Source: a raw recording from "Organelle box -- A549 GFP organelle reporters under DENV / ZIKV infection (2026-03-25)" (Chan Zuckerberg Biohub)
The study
Live A549 human lung adenocarcinoma cells, each well carrying one GFP-tagged organelle marker, were imaged in 3D every 6 h on a spinning-disk confocal in two uninfected wells, a Dengue virus well and a Zika virus well.

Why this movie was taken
It is one of nine fields from the Zika virus well (D2) with this marker, part of a collection comparing organelles and cell shape across conditions; it was not chosen for what it shows. Left panel: GFP-tagged H2BC21, a chromatin marker, as a maximum projection that may not span the cells' whole depth, with gamma 0.7; the brightest parts can saturate. Right panel: label-free phase of the same field, one plane, reconstructed from brightfield. Scale 0.353 µm per pixel. There are only 4 frames, at 0, 6, 12 and 18 h after the first; filming began a few hours after virus was added, exact delay and dose not given. Cells can move, divide or detach unseen between frames. No channel reports which cells are infected. Contrast is fixed; bleaching, drift and focus are not corrected. Fields of one well may overlap and are not independent replicates.

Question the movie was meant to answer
In a well given Zika virus, what happens, if anything, to the cells' chromatin, nuclear shape, number and overall form over 18 h?

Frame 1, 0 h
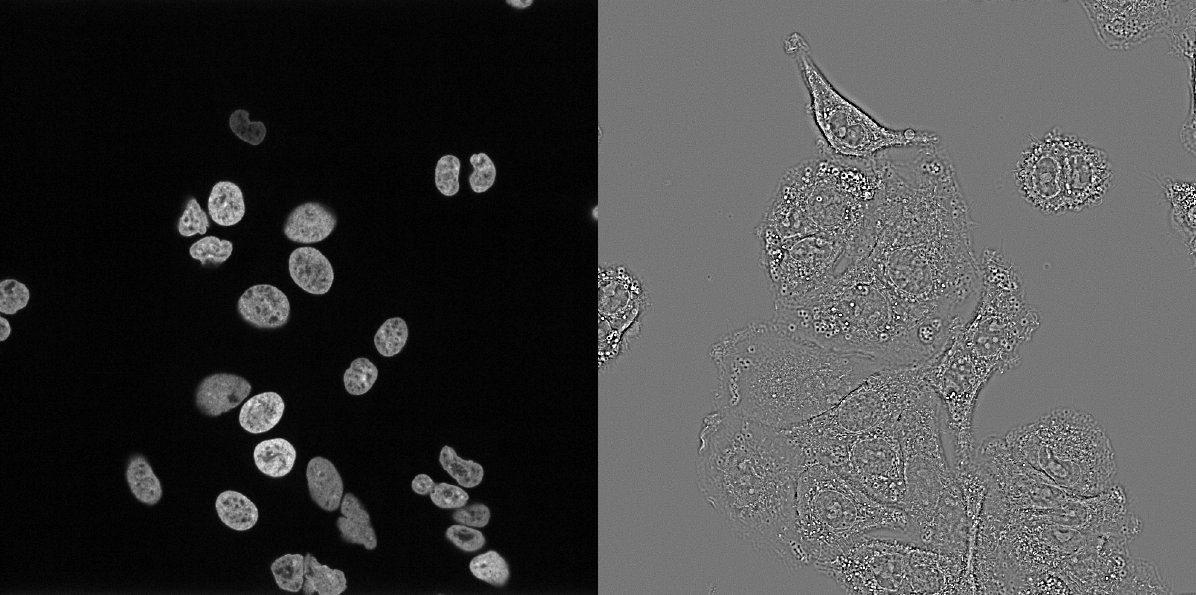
The A549 cells are an epithelial tumour line growing as a flat, adherent island, and GFP-H2BC21, a core histone packed into nucleosomes, reports where their DNA lies and how tightly it is packed. Zika virus copies its RNA on ER-derived membranes in the cytoplasm, so any effect on chromatin would largely be indirect, through stress, cell-cycle changes or death, although its NS5 protein can enter nuclei. In other work, perinuclear replication sites can indent nuclei, and late infection can cause vacuolation and apoptosis.

At this point, a few hours or more after virus was added, the population looks alive and in interphase. Most nuclei are smooth ovals with finely textured chromatin and histone-poor holes, the larger ones probably nucleoli; none shows mitotic chromosomes or the dense fragments of apoptosis. Phase shows mostly spread cells in contact, many with granules or vesicles around the nucleus.

Some nuclei are already lobed or notched, one small round nuclear body lies in the lower cluster, and an isolated rounded cell appears to hold two facing, indented nuclei, either binucleate or a recently divided pair. Early infection could contribute, but so could the nuclear irregularity common in aneuploid tumour cells. This frame is therefore a baseline for the well, not a pre-infection state.

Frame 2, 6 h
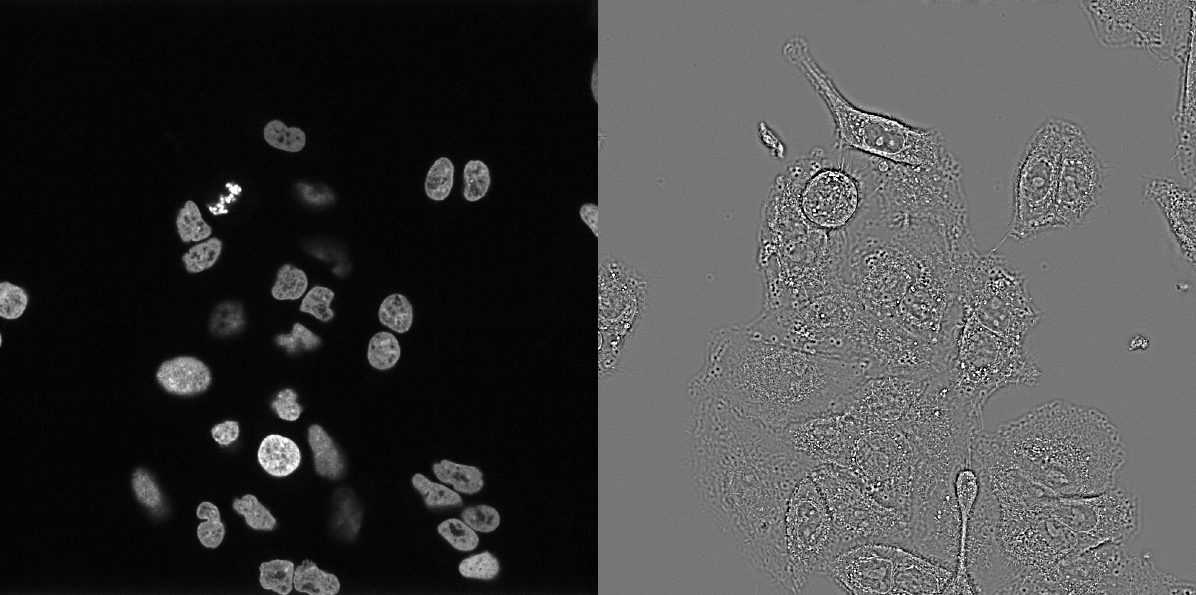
The population is still cycling: one cell in the upper island has entered mitosis, rounding up while its H2BC21 signal condenses into an intense, irregular plate. The smooth, intact cell around it argues for prometaphase or metaphase rather than apoptotic fragmentation. The isolated two-nucleus cell has respread, and a boundary now separates its smoother, oval nuclei, so the earlier note's recently divided pair fits better than a binucleate cell.

In the island's centre, several large ovals have given way to more numerous, smaller, often notched or bilobed nuclei: three ovals in the upper centre have apparently become six nuclei, and two farther down have probably become two each. That suggests unseen divisions followed by imperfect nuclear reassembly, as can occur in aneuploid cells. Six-hour gaps and cell movement prevent certain lineages, and Zika-related nuclear deformation remains possible. A few faint, blurred nuclei probably lie out of focus rather than losing chromatin.

A slender process crossing the lower island has contracted into a teardrop with a thin tail. It holds no histone signal, so it is probably the retracting arm of a cell whose nucleus lies elsewhere, rather than a whole cell rounding up. No widespread chromatin collapse or vacuolation is evident.

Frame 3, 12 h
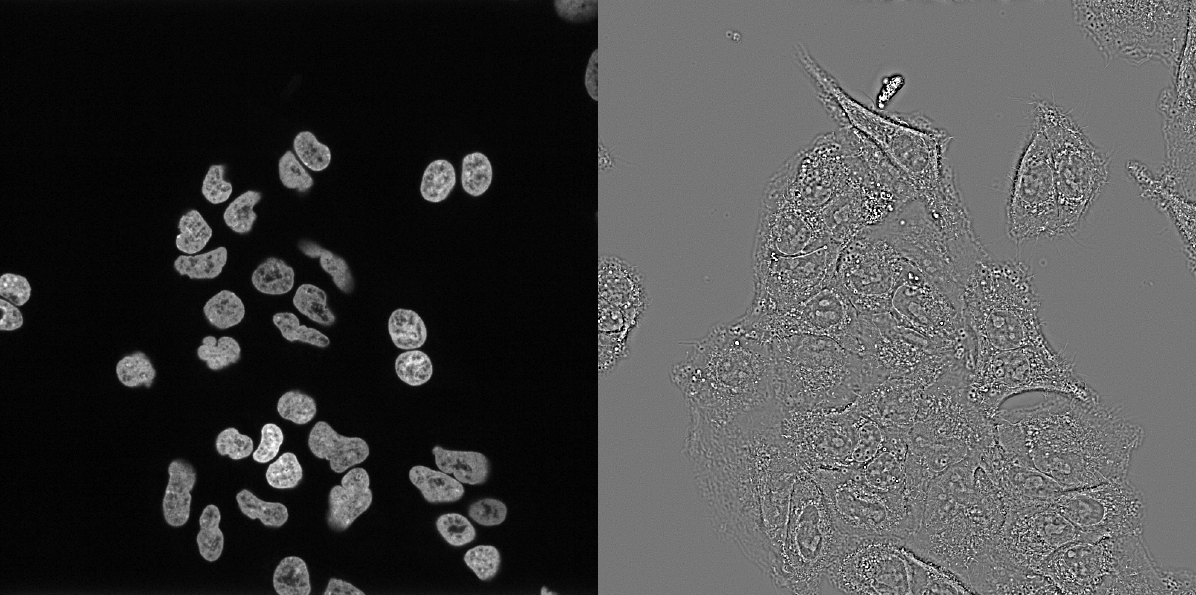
The island keeps proliferating. The mitotic cell of the upper island has divided: its condensed plate is gone, and two decondensed, notched nuclei lie where it stood, so chromosome segregation and nuclear reassembly were completed. Lower down, the large, bright, round nucleus, probably in G2, has been replaced by two smaller ones that each carry a little over half its histone signal, as expected if replicated chromatin was shared out. The large oval nucleus at the left has probably divided in the same way. Meanwhile both nuclei of the isolated pair, and both on the right flank, have enlarged and gained roughly 1.7-fold in signal, which suggests DNA replication toward the next division, although focus may add to the gain.

The nucleus now beside the one at the island's tip need not be new: a faint nucleus lay just below at 6 h, and neither has lost signal, so cell movement explains the pairing better than division. The other faint nuclei are also mostly sharp now, supporting a focus explanation. Several nuclei are strikingly lobed or waisted, while others have become rounder; imperfect reassembly, crowding or Zika-related cytoplasmic remodelling could all contribute, and these data cannot separate them. The teardrop-shaped process has withdrawn. No apoptotic chromatin collapse or widespread vacuolation is evident, so any infection has not stopped division across this field.

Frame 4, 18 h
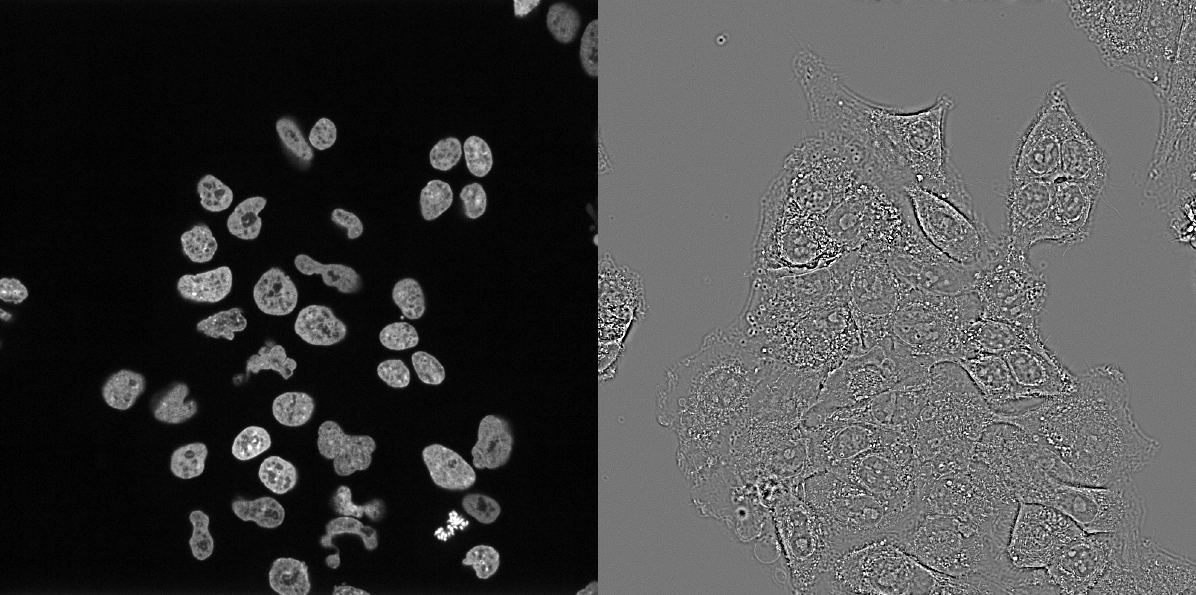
The population is diverging: some cells keep dividing, others' nuclei deform severely, and the first deaths appear. The isolated sister pair has become four cells, so both sisters divided, and the two round nuclei on the island's right flank have apparently also become four, with a tiny micronucleus beside one. Lower right, a nucleus that was in interphase at 12 h has condensed into intensely bright, separate clumps inside a cell still intact in phase, which favours prometaphase, though apoptotic fragmentation is not excluded.

At the island's lower-left edge a cell has probably died. Granular debris and balloon-like membrane blebs lie where a spread cell with a waisted nucleus stood, and that neighbourhood has one nucleus fewer. At the right border of the field, a shrunken, highly refractile cell holds compact chromatin spheres, consistent with apoptosis. Nothing shows whether either was infected.

Elsewhere, nuclei have become jagged, deeply cleft or horseshoe-shaped, some with small chromatin bodies beside them. The large waisted nucleus of the lower island gains a lobe while its total histone signal stays the same, so it reshaped without dividing. In Zika-infected A549 cells, replication vesicles cluster on one side of the nucleus inside a microtubule cage (PMC13288479), so a viral contribution is conceivable. However, uninfected wells of this experiment also hold cleft, horseshoe-shaped and fragmented nuclei, so mis-segregation and tumour-cell irregularity are sufficient explanations. The distorted nuclei keep textured, uncondensed chromatin, unlike classical apoptosis.

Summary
H2BC21 marks chromatin, so it reports chromosome condensation, division and nuclear shape, while Zika virus replicates in the cytoplasm and would deform nuclei mainly indirectly. At 0 h, some hours after virus was added, most nuclei were smooth interphase ovals, although a few were already notched. At 6 h one cell had rounded up with condensed chromosomes, and by 12 h two decondensed nuclei lay in its place; several large ovals were also replaced by pairs of smaller nuclei. Proliferation continued: whole or partial nuclei in view rose from roughly 30 at 0 h to just over 40 at 18 h, including some at the edges, where cells can enter or leave. The isolated pair and the right-flank pair gained histone signal by 12 h; by 18 h the isolated pair had become four cells and the right-flank pair apparently had too.

Irregular nuclei became more prominent from 6 h. By 18 h some were jagged, multilobed or horseshoe-shaped, with small chromatin bodies nearby. Their chromatin stayed textured, and most cells remained spread and attached. A second condensed nucleus at 18 h is probably in prometaphase. Also at 18 h, a cell at the lower-left edge had apparently died, leaving debris and balloon-like blebs, and a shrunken cell with compact chromatin spheres lay at the right border.

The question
The movie answers this partly, and comparison with uninfected wells gives no reason to credit Zika virus with the changes. Cell number rose and division persisted. Counted in one way, fluorescent objects, including edge nuclei and fragments, rose from 29 to 46 here, against 23 to 39, 25 to 43 and 29 to 47 in three uninfected fields. Chromatin showed no widespread collapse, with two probable deaths by 18 h. Clearly indented nuclei rose from 4 of 21 to 13 of 34 here. Uninfected fields together had 16 of 47 at the start and 16 of 92 at the end, and included cleft, horseshoe-shaped and fragmented nuclei, while a second Zika-well field had none of 21, then 4 of 37. The rise is thus particular to this field, its end value lies within the range of single uninfected fields, and focus affects such scores. Infected cells are not identified, there is no pre-infection frame, and a few fields are too few to exclude a modest effect.

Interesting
1. One large lower-island nucleus appears to progress from oval (0 h) to waisted (12 h) to multilobed (18 h) without separating. Its histone signal rose about 1.5-fold by 12 h, then held steady while a lobe was added, so the last step at least was reshaping without division. The earlier rise could be S phase, focus or an unseen failed mitosis. I am moderately sure of the shape change but not of the cause. Imaging every 5–10 min with lamin, tubulin and viral-antigen labels would separate these.

2. Two jagged or horseshoe-shaped nuclei with a nearby chromatin body lie at 18 h close to where one large, already lobed nucleus lay at 12 h. They may be daughters of a faulty division or pieces of one fragmented nucleus. Zika infection raises the frequency of lagging chromosomes and micronuclei in neural progenitors (PMC5180086), but uninfected A549 cells here form similar nuclei. Confidence is low to moderate. Lineage tracking with centromere and γH2AX staining, plus 3D stacks to exclude overlap, would test this.

3. In the isolated pair, both sisters divided within the same 6 h interval, and the right-flank pair apparently did likewise; all four nuclei had gained signal together beforehand. This fits the similar cycle lengths of sister cells seen across many cell types (PMC7018508). Confidence is high for the first pair and moderate for the second. Comparing sister synchrony with an infection reporter would show whether infection disrupts it.

